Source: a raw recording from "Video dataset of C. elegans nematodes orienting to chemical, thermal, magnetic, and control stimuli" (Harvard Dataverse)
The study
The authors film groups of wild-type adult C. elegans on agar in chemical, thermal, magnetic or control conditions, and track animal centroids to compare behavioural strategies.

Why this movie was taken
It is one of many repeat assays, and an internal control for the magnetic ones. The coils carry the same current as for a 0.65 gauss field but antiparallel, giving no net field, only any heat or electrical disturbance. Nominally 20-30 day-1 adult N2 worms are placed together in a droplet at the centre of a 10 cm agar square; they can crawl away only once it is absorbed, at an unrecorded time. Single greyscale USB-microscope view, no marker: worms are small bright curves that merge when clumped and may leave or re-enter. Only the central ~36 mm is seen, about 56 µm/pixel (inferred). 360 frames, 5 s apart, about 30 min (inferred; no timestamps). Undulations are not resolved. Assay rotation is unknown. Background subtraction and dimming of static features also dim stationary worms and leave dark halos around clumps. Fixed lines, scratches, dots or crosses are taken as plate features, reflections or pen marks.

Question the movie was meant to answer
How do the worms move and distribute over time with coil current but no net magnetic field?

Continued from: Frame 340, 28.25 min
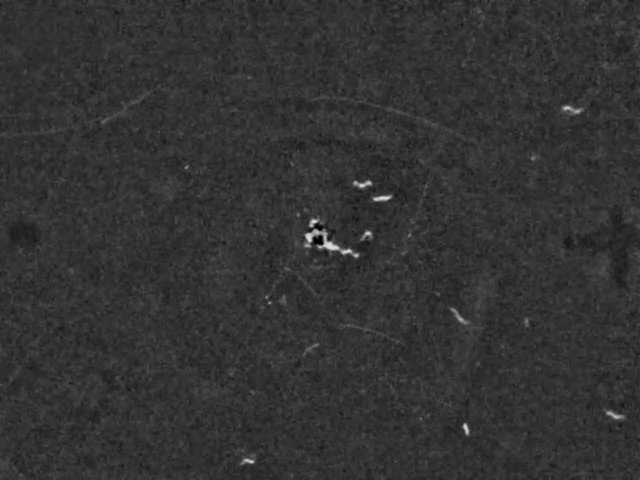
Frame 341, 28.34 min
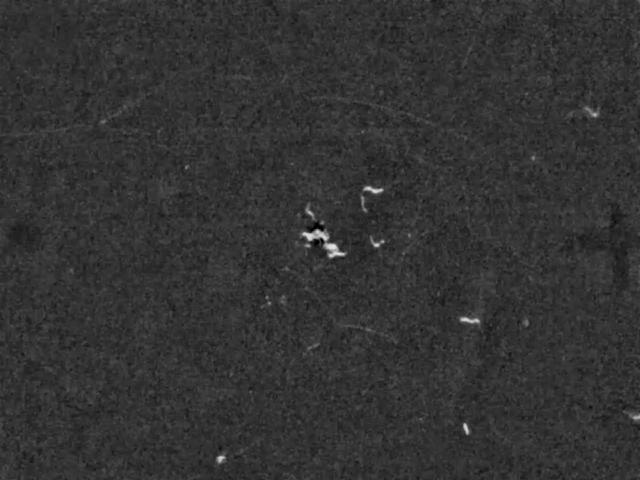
The clump lets out another worm while its long chain fails to pull away. A body folded on the upper margin at 28.25 min now stretches outward about 1.5 mm from the centre, with a gap behind it; it is still close enough to be recaptured. The chain has drawn back by about 0.8 mm within 5 s, and its bodies now overlap beside the hub. Reversal by the leading worm or pull from residual film would look alike.

The worm that peeled off gains about 0.7 mm and bends into a V, probably reorienting. The upper pair comes nearly end to end again, one now crosswise to the other; their identities are unclear, and similar local turning explains this without attraction.

Farther out, three worms run at 0.2-0.3 mm/s, one reaching the view's edge. One low worm has not moved, so it is pausing or is a mark. Headings remain mixed, with no sign of a directional coil effect.

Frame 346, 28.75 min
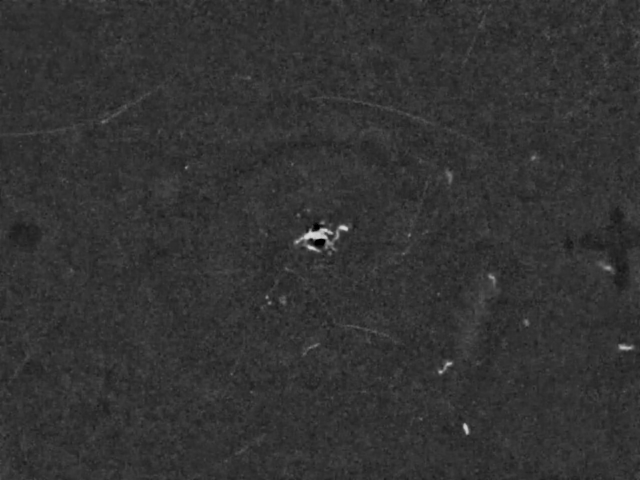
The clump takes worms back, so the net release seen since 27.75 min stalls. One of the upper pair runs toward it at nearly 0.3 mm/s and appears merged by 28.50 min, about when the worm stretching from the upper margin also withdraws. Another body reaches almost 2 mm to the left at 28.59 min, then shortens back within 5 s. Contact and a trace of film probably hold whichever animals leave part of the body at the hub, though voluntary reversal would look similar. By 28.75 min the mass is again an open, branched group, with one curved body reaching outward.

Free worms remain vigorous. The other upper worm and the one that peeled off earlier come close, then part, ending 8-10 mm out. The lower-right worm stalls, balls up at 28.50 min and departs on a new course, consistent with an omega turn. Three worms leave the view, one at the lower limit after doubling back and two at the right, and two enter at the right; the upper exit is too far from either entry to be the same animal, so more worms are outside. Five moving worms are clear, with no shared heading.

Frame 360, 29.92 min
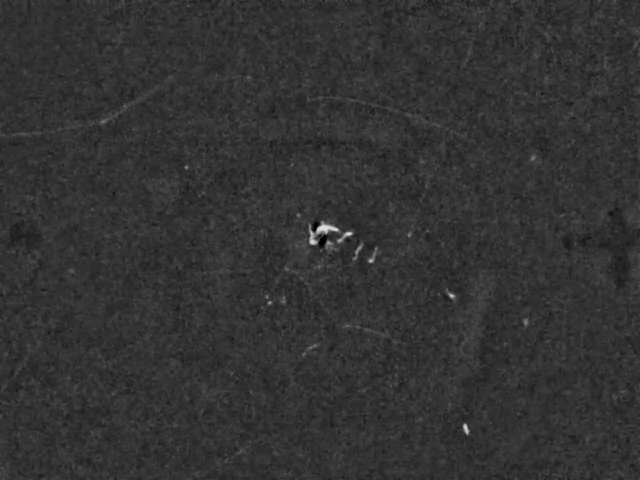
The group ends only partly dispersed: outer worms run out of view while the clump still trades worms at short range. Four outer worms leave by 29.75 min, two at the right and two at the lower limit, one sustaining about 0.35 mm/s. The upper worm first dithers at 0.1 mm/s or less, then from 29.50 min runs at about 0.2 mm/s to 8 mm out, a switch typical of search off food.

Around the clump, bodies detach on several sides at 28.92-29.50 min but stay mostly within 2.5 mm. Those on the left and below are probably recaptured, while by 29.92 min three lie in a row to the right, the farthest about 3 mm out. Residual film or overlap probably holds the rest.

The last departures all favour the right and lower sides. Those outer worms were already there, and assay rotation is unknown, so this does not establish a coil effect. Normal speeds and turning argue against obvious locomotor impairment by coil current. The unmoving lower object is probably a mark or an inactive worm.

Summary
Dispersal depends on whether a worm's body bends, gripping through a thin water film, can overcome whatever holds it to the group, probably surface tension in leftover droplet liquid plus entanglement. At 0 min nearly all visible worms formed one mass 2-3 mm across. Until about 12 min they kept bending, and the clump loosened and drew back; the few that got out circled within 3 mm and returned, while one or two free worms roamed farther out. Three worms got clear at 12.5-13.33 min, but all rejoined by about 14.4 min, one from 7 mm away. Sustained shedding began at about 19.25-20.84 min, when clear worms rose to seven, probably because the film had thinned. Freed worms then mixed runs, often 0.2-0.35 mm/s, with sharp turns and returns, as in local search off food. From 23 to 27 min new releases were offset by rejoining and by worms leaving the view, so five or six stayed clear. A net release at 27.75-28.25 min soon stalled. By 29.92 min several outer worms had left the view, three lay just beyond the clump, and a residual group still held together.

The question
The movie answers this partly. With coil current but no net field, worms crawled and turned vigorously, stayed mainly clumped for about 19 min, then spread in several directions without an evident shared heading. The 0 and 15.50 min frames show retention; 22.50 min shows worms on several sides; 27.50 and 29.92 min show incomplete dispersal. Late worms favoured the right and lower sides, but they were few and the assay rotation is unknown. Worms leaving the view make the final distribution incomplete. Retention followed by late, partial release is not peculiar to this recording: three other sham-current movies, one with the Earth's field cancelled and one with a 0.65 gauss field also begin as a clump and still hold a residual cluster at the end, with free worms at similar top speeds, though the timing and extent of shedding vary. None of these is known to be a current-off assay, so subtle effects of heat or electrical disturbance are not excluded.

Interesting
1. Release was late and reversible, with arms of overlapping bodies extending and retracting. Patchy residual film could act as a tether: in dense *C. elegans* groups, surface tension of water around colliding worms attaches them against the force of their muscles, more strongly at high humidity [PMC6379388]. I am moderately confident, since entanglement or voluntary reversal would look similar here. Imaging the liquid edge at high resolution while varying humidity would test it.

2. Worms often turned back 5-15 mm from the clump, too far for its liquid to pull them, and some ran straight in and rejoined. This probably reflects local search, but attraction to neighbours is possible, since indole ascarosides can attract hermaphrodites [PMC3254649]; confidence is low to moderate. Compare returns with simulated random turning, with single worms and with pheromone-deficient *daf-22* mutants.

3. Free worms were not faster late than early. From one 5 s sample to the next, the fastest tenth of steps exceeded about 0.31 mm/s both in the first 4 min and after 20 min. Crawling slowed in between, mainly because the one outer worm that dominated that period spent about half its time nearly still, often curled. That animal may have been fatigued, injured or simply in a prolonged dwelling state; confidence in a cause is low because it is one worm. Tracking many single worms for 30 min, with agar temperature recorded and the current off in half the assays, would show whether such dwelling is common.

